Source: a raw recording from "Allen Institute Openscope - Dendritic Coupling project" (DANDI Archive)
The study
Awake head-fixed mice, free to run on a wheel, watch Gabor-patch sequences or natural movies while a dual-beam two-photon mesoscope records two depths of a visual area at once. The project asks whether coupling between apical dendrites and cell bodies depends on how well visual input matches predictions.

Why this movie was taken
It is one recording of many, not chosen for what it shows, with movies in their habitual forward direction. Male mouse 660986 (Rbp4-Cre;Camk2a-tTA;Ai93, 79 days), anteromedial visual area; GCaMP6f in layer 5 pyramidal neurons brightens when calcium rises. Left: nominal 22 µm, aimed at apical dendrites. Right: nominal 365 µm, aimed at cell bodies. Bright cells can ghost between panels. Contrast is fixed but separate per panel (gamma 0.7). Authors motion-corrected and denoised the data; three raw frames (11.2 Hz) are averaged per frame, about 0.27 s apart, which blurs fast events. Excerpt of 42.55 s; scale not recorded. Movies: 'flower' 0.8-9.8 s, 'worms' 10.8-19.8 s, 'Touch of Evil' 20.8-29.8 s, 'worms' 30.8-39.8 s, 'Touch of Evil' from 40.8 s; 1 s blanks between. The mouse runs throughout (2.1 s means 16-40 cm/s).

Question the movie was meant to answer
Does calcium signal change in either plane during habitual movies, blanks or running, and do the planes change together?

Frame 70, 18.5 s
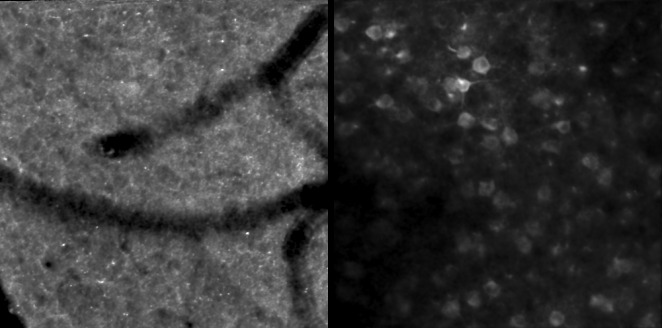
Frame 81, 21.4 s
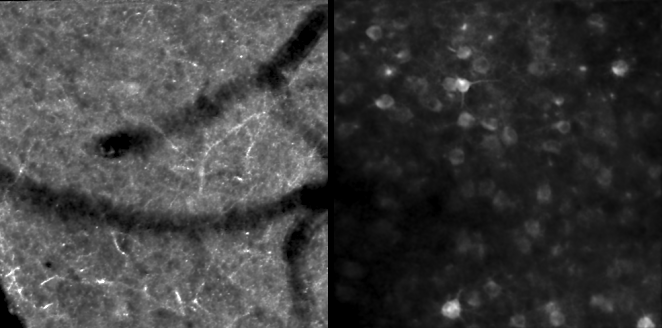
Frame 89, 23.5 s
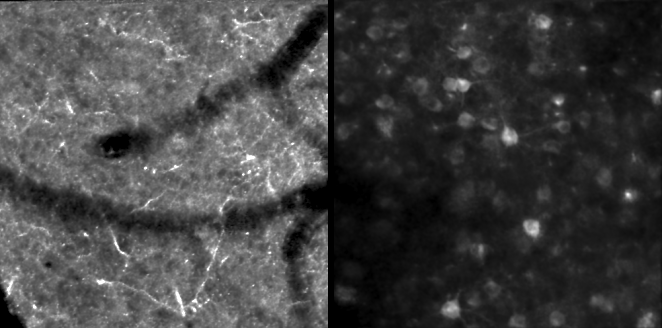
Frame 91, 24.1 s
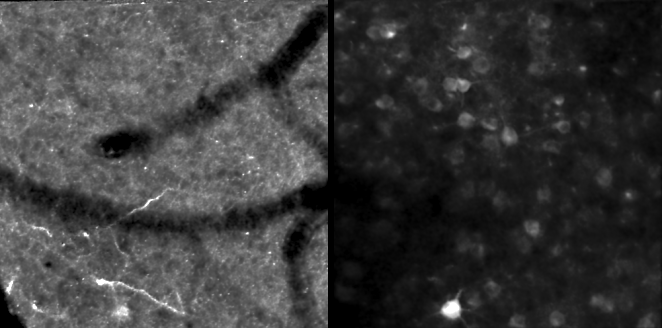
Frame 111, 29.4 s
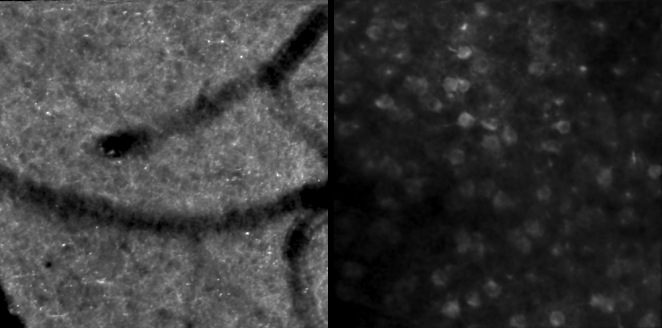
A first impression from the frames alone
Candidate tuft branch is already bright while its matched soma is still climbing, then the soma bursts. At 23.5 s the oblique branch over this soma is strongly lit while the soma is only moderately bright. By 24.1 s the soma and its own processes are intense, and the same branch is one of the few still lit after the plane-wide wave collapsed. The soma is still bright at 25.4 s. The order here is dendrite strong, then soma peak. Back-propagation alone predicts soma first or both together. In other work, a dendritic calcium spike can turn modest firing into a burst, and that is one reading here. Slow somatic calcium build-up during a long burst could give the same order, and no trunk links the two.

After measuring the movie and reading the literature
Dendrite and cell body light up together
In one large event a nerve cell's upper branches reach half brightness a fraction of a video frame before its cell body, but both rise sharply on the same frame and a slower calcium signal in the cell body is enough to explain the order.

The test that would settle this, deconvolving raw 11.2 Hz traces across the session with a traced trunk, cannot be run here. One cell and three somatic events are available.

Layer 5 pyramidal cells send a dendritic tuft to the cortical surface. A tuft brightening before its cell body could mean a dendritic spike triggered the burst. The soma low in the deep plane is the best match for these branches (correlation up to 0.94, against 0.61 for the next cell), but the trunk is unseen and other dendrites cross the oblique branch.

The described frames are real. In 2 of 2 large events, however, soma and branches make their steep rise on the same frame. At 23.5 s, 6 of 6 branch pieces reach half height before the soma, by 0.06-0.24 s, less than one 0.27 s frame. At 10.7 s, 5 of 6 do, by 0.03 s at most. The soma also crept upward before 23.5 s while most branches stayed flat, though a neuropil wave explains part of that.

Averaging three frames and slow indicator kinetics can produce this order. The soma keeps 64-75% of its signal per frame and most branches about 40%. A slower decay applied to the branch trace, without delay, reproduces the soma in both large events. Simulated common drive gives lags of 0.24-0.54 frame for events of 0.6-0.9 s; the measured lag is 0.36.

Some results go the other way. On unsaturated pixels the 23.5 s lag exceeds 89% of 56 candidate events in this movie, correcting my earlier mid-range figure. The soma's ghost fits a quarter-frame branch lead, whereas full-soma fits prefer a quarter-frame soma lead. One other movie has a negative median lag, from 7 events. Allowing leads and lags of three frames, same-frame was commonest in 5 of 5 movies (28 of 38 candidate somata here), with much scatter in the others.

At 21.4 s the soma reached half its later peak while clean branches reached a tenth or less. That is one event of three; a linear filter does not explain it. Francioni and colleagues (PMC6974354) report that about 40% of layer 5 somatic events fade before the tuft and that somatic transients rise and decay more slowly. What is left as new is one example in another area.

Seen: same-frame onset, slower soma decay, one soma event with little tuft. Untested: the cause, and whether tuft or soma led by tens of milliseconds. Dendritic triggering is not supported, but a lead of about 0.1 s is not excluded.

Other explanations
1. A tuft calcium spike led and turned modest firing into a burst. About 12%. For: 6 of 6 pieces earlier at 23.5 s; lag in the top 11% of the movie. Against: same onset frame; soma already creeping up; the 10.7 s event shows almost no lead; kinetics plus event length give the same lag. The deciding test, raw 11.2 Hz deconvolution over the session, cannot be run here.
2. Soma-first firing and back-propagating bursts recruiting the tuft. Compatible with the main account and not separable at this rate. For: the creep at f86-88, and the 21.4 s soma event that barely reached the tuft. Against: a neuropil wave raises the surround too (annulus 19 to 57 units).
3. Branches of another cell. About 5% for the whole set. Against: this soma is the best match by far. Locally true: another dendrite meets the oblique branch at f83 and others crowd its distal end at f88-90.
4. Crosstalk. A ghost exists (slope 0.12) but is spatially separate and decays like the soma; it does not make the branch signal.
5. Display scaling and soma saturation. These contribute to 'strong branch, moderate soma' by eye but do not create the lag, which is larger in unsaturated pixels.

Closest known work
PMC6974354 (opened), Francioni et al. 2019, is nearest. Same: L5 soma and tuft in awake mouse visual cortex, tightly coupled transients, slower rise and decay in the soma, about 40% of somatic events attenuating before the tuft. Different: V1, GCaMP6s, semi-simultaneous planes in traced neurons; here AM, GCaMP6f, two simultaneous planes, trunk not traced. Left as new: only one more example in another area.
PMC13537764 (passages opened). Same: L5 tuft and soma imaging, deconvolved because compartment kinetics differ. Different: frontal cortex, GCaMP8m, learning task.
PMC3693071 (abstract only): somatic burst spiking and dendritic calcium electrogenesis.
Beaulieu-Laroche et al. 2019 is cited in PMC10860604 for strong coupling; the search did not return it, so it was not opened.

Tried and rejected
- My first population comparison picked pairs at zero lag and used a saturated soma; it placed the target mid-distribution (0.12 frame). Repeated with lags of -3 to +3 frames and unsaturated pixels, the target is 0.36 frame, above 89% of events. The later result is used.
- Best lag in the main movie: same frame in 28 of 38 candidate somata, soma later in 5, soma earlier in 5. Other movies are noisier, with many matches at long lags likely to be chance or shared network events. One seed in a check lay off the bright soma. None are traced neurons.
- In rec_15985108 the median half-rise was -0.32 frame (soma earlier, 7 events), against a general somatic delay.
- Pre-burst soma climb as proof of soma-first: rejected, partly neuropil.
- ll1 as an early leader: rejected, contaminated by other activity; its decay (0.69, 0.49) also breaks the fast-branch pattern.
- Zero-tuft soma events in rec_15985663 (9 of 52): decay tails or split masks, not used as a rate.
- The simulation assumes rise times (0.05-0.1 s) and a square drive.

